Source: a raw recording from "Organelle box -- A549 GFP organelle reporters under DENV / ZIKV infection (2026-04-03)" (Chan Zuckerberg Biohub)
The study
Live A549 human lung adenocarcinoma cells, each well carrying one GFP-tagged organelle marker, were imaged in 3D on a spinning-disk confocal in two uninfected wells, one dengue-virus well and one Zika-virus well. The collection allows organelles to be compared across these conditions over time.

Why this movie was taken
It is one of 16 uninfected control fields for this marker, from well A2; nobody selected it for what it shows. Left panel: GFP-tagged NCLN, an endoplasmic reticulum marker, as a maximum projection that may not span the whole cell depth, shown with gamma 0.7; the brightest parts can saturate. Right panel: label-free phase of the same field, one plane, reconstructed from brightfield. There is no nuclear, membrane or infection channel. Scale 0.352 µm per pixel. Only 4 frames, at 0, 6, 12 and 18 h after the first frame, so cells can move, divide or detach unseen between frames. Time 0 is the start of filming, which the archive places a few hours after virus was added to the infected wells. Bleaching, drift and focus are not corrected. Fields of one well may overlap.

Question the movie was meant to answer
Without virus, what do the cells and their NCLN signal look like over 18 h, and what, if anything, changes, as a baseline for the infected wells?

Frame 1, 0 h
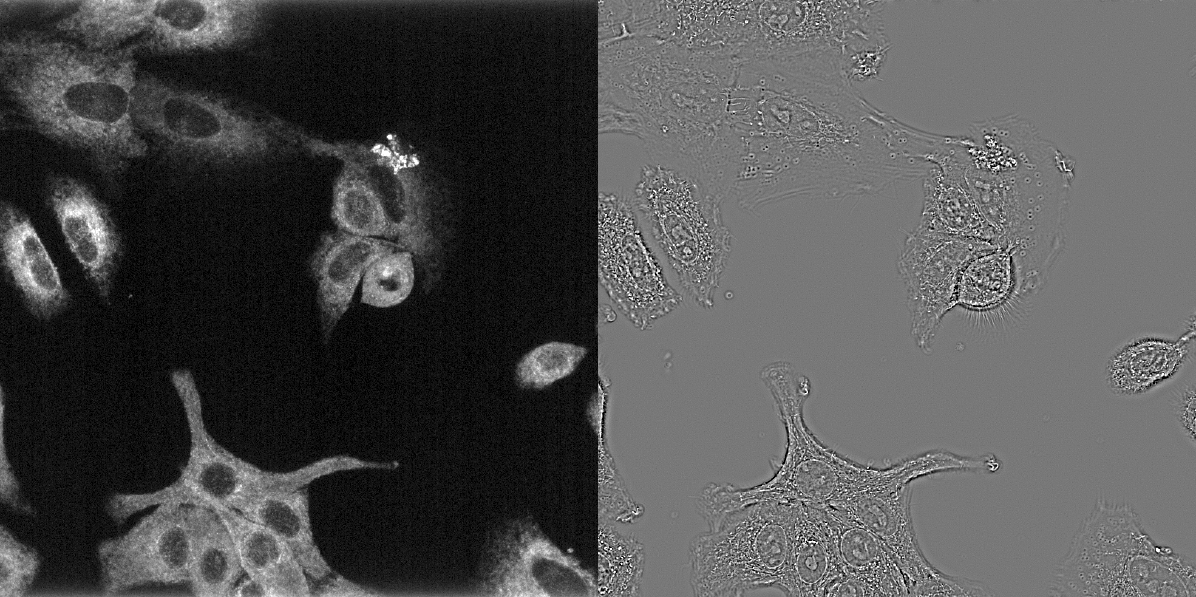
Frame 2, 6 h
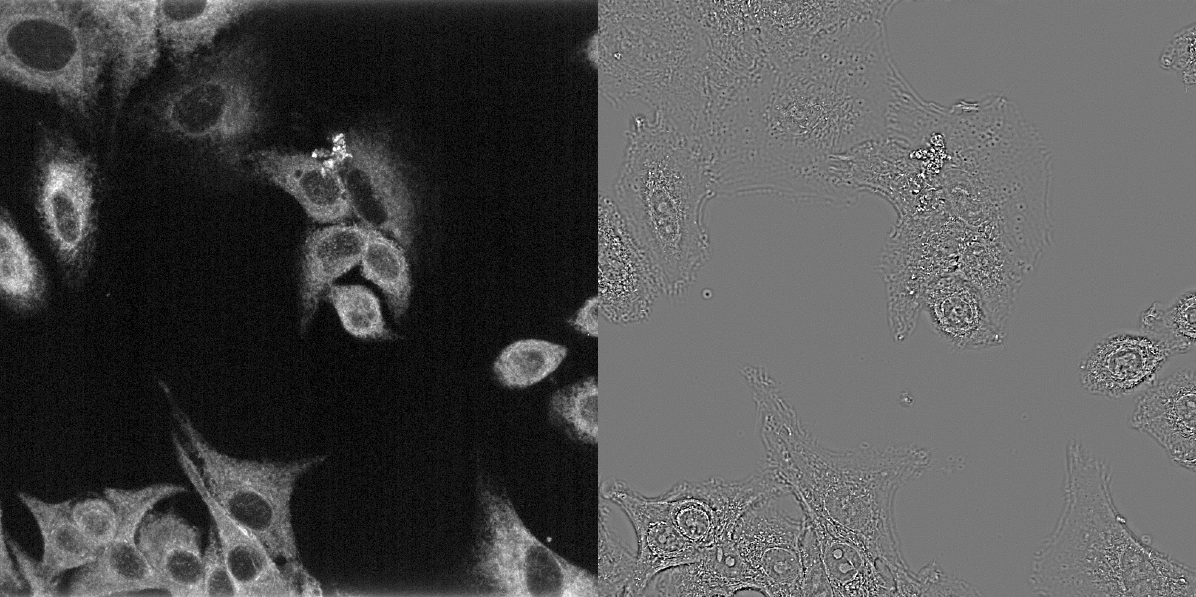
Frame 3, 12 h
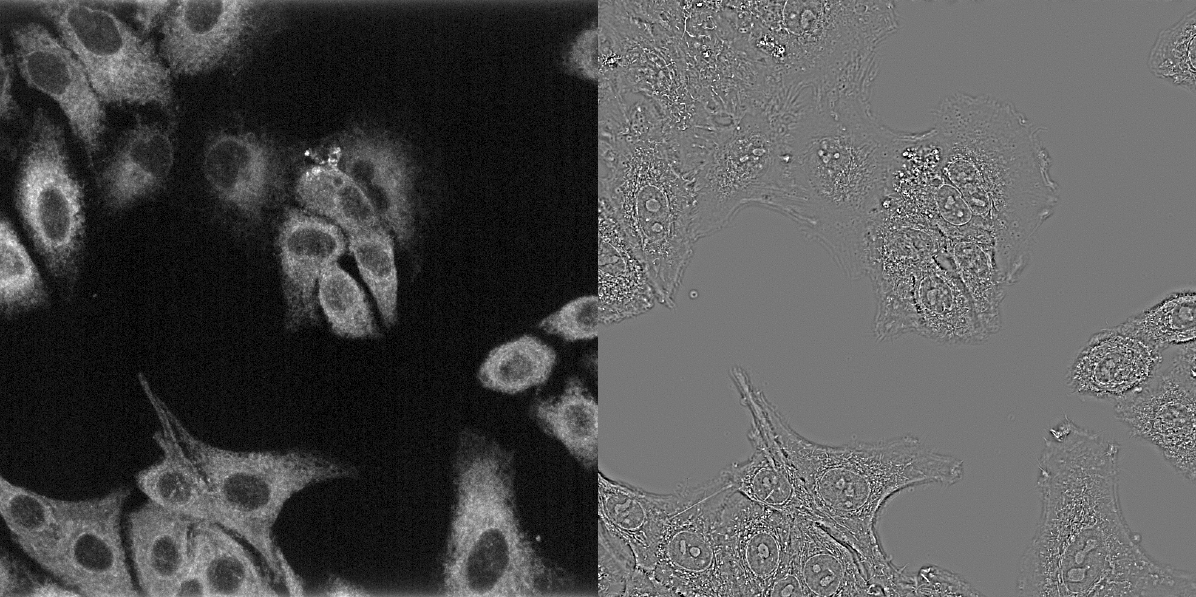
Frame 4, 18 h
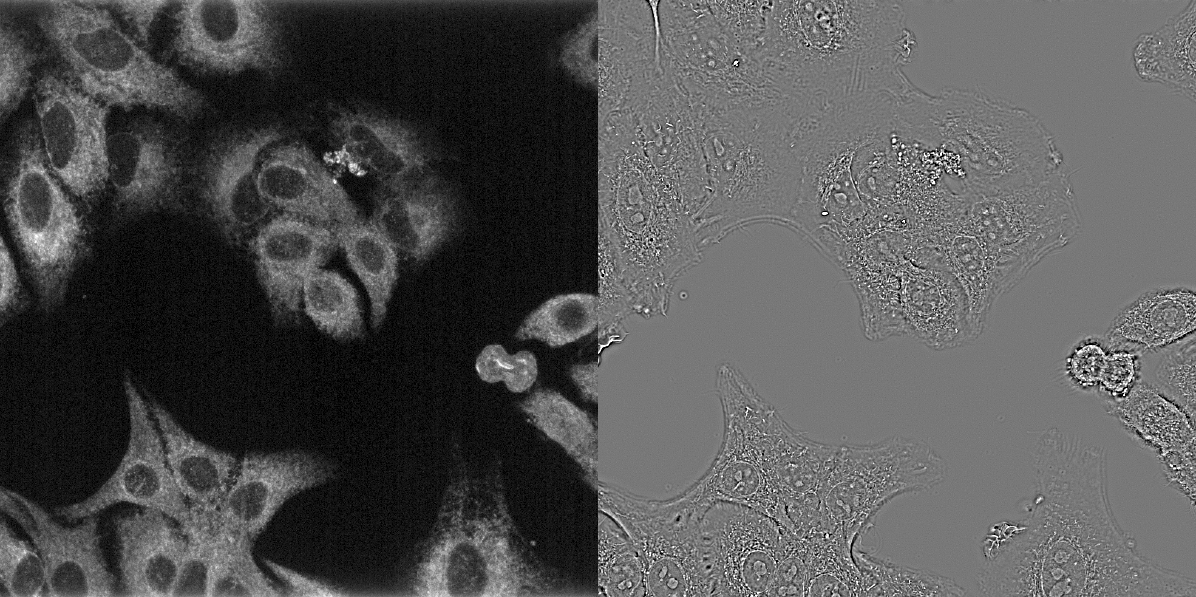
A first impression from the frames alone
Bright NCLN streak through the cytokinetic neck, with shorter bars in the lobes. Seen: both refractile lobes are filled with NCLN and lack the usual large dark nuclei; a bright streak runs through the furrowed neck close to the division axis, with shorter bars elsewhere in the lobes. Inference: ER may be packed along the central spindle or caught between the daughters, or stacked on chromatin as nuclear envelopes reform. An axial streak fits the first better, because membrane capping chromatin would more naturally lie across the axis. A translocon-associated protein enriched at the division site would be worth knowing about, but one projected frame cannot separate enrichment from a fold or overlap of the two lobes.

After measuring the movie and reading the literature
One dividing cell with a bright membrane streak
One uninfected cell caught pinching in two has a thin bright band of endoplasmic-reticulum label through its neck, but two other pinching cells lack it and somewhat weaker bright patches occur in 4 of 5 cells at an earlier stage of division, so it may be a chance bundle of membrane; why it lies there could not be tested.

What could not be tested comes first. There is no depth stack, DNA or tubulin label, second ER marker or minute-scale film here, so the cause of the streak is open. The description rests on one cell in one frame.

That description holds. In the last frame of this uninfected field a cell at the edge of the right-hand group is pinching in two; six hours earlier one interphase cell lay close by. A thin bright band of NCLN-GFP, about 8 µm long and 1 µm wide at half-height, runs through the neck within about 10 degrees of the cell's axis. It peaks at 2.6 times the cell median and holds about a tenth of the projected signal. Noise from the cell's own pixels stops at 1.43 times. Three shorter bars lie elsewhere in the lobes.

Could the projection have made it? Partly. A maximum projection cannot tell a rod from a sheet seen edge-on, nor place it inside the neck rather than above or below it. Overlap of the two lobes is unlikely, since their boundary would run about 80 degrees from the streak. Gamma was undone and saturation is two pixels.

Does it belong to the division site? Among furrowed cells it is present in 1 of 3. The two without it, in the dengue and Zika wells, reach 1.52 and 1.55 times, and their exact stage and infection are unknown. The neck median is no higher than the lobes' (1.02). Among five rounded or spindle-shaped cells with a clear chromosome zone, 4 of 5 carry a bright patch of 2.05-2.29 times away from any neck (3 of 5 without one at the mask rim); none of 3 interphase measurements reaches 2.0. So bright local NCLN is common in the few dividing cells counted here, and a bundle or sheet of mitotic ER lying across the neck is my preferred account, at about even odds. Conversion of ER tubules to sheets in mitosis is established.

Several results speak against it. The streak is brighter than every accepted patch. Its near-axial direction would arise by chance about once in nine. The two other furrowed cells hold no such patches, so these are not simply kept into cytokinesis. ER drawn along the central spindle for a few minutes therefore stays a serious rival, and membrane settling on chromatin may explain the shorter bars.

The record has no paper. The nearest work I opened places ER-derived, sorcin-positive vesicles at the central spindle, furrow and midbody of mouse cells. What is left is one NCLN rod in one human cell. I found no report of NCLN in dividing cells, but ten searches cannot show there is none. The original stack would be the cheapest next step.

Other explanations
1. ER drawn along the central spindle or held in the closing furrow, a brief normal stage (about 26%). For: position, near-axial direction, greatest brightness of any feature measured. Against: absent in 2 of 3 furrowed cells; neck median not raised; most of the streak is on one side. Untested: no tubulin channel; the three cells are not at a known same minute.

2. ER or nuclear-envelope membrane on a reforming nucleus, edge-on (about 16%). For: the left end borders the pocket at (491,364), and two bars flank the pocket at (520,367). Against: the streak continues along the axis, away from the pocket. Untested: no DNA channel. Fits the short bars better than the streak.

3. Overlap or fold of the two lobes in projection (about 5%). Against: a lobe boundary would follow the notch chord, about 80 degrees away; in a maximum projection overlapping layers do not add (inference). Not excluded without the stack.

4. Noise, saturation, debris or death (about 3%). Noise limit 1.43x, 2 saturated pixels, no matching phase body. Lobes are blebbed, but so is the furrowed cell in the DENV well.

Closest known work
NEAREST OPENED: PMC3888430 (passages read). Sorcin and ER-derived vesicles in 3T3-L1 cells gather in the central spindle, cleavage furrow and then midbody; the authors state that ER proteins localise to furrow and midbody. Same: ER-related signal at the division site. Differs: sorcin is a calcium-binding protein, vesicles rather than a rod, mouse cells, no NCLN. What is left as new: one NCLN-GFP rod in one A549 cell, with cause unknown.

PMC13337110 (passages read): mitotic HeLa ER; tubular proteins gather at centrosomes, sheet proteins move outwards; telophase ER inheritance scored. No neck streak in the passages read, no NCLN.

PMC5021524 (passages read): tubule-to-sheet conversion of ER in mitosis.

PMC6286407 (passages read): ER deposited on chromatin disks, sealed by ESCRT-III where spindle microtubules cross. Relevant to the short bars.

PMC3794981 (passages read): C. elegans ER surrounds the spindle through telophase; OSTD-1 depletion gives ER clumps and furrow defects.

PMC7505659 (opened): NCLN in the multipass translocon; no match for mitosis, mitotic, cell cycle or cytokinesis.

Not opened: PMC11050551, PMC6713755 (openings only).

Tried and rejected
Pixel noise: rejected. Lobe-edge overlap: disfavoured, not excluded. General neck enrichment: median not raised. Phase counterpart: none.

CORRECTED after a repeat with one mask method: the 2.49x first measured in uninfected2_5 frame 1 lay at the mask border and falls to 1.68x; the other patches fall slightly (2.25 to 2.16, 2.42 to 2.29, 2.13 to 2.05, 2.18 to 2.05).

DISCARDED as bleed from a neighbour on the mask rim: 2.93x (3.35x) in uninfected1_6 frame 3 (rim 96%), 1.91x in uninfected1_6 frame 2 (rim 72%), and the patch between the late pair in uninfected1_6 frame 4. The 2.29x patch of uninfected2_5 frame 2 was kept although 56% of it is on the rim, because by eye it lies inside the cell; without it the count is 3 of 5.

Masks are hand-placed and cell stage was judged by eye. Four listed movies could not be opened within the limit of five.

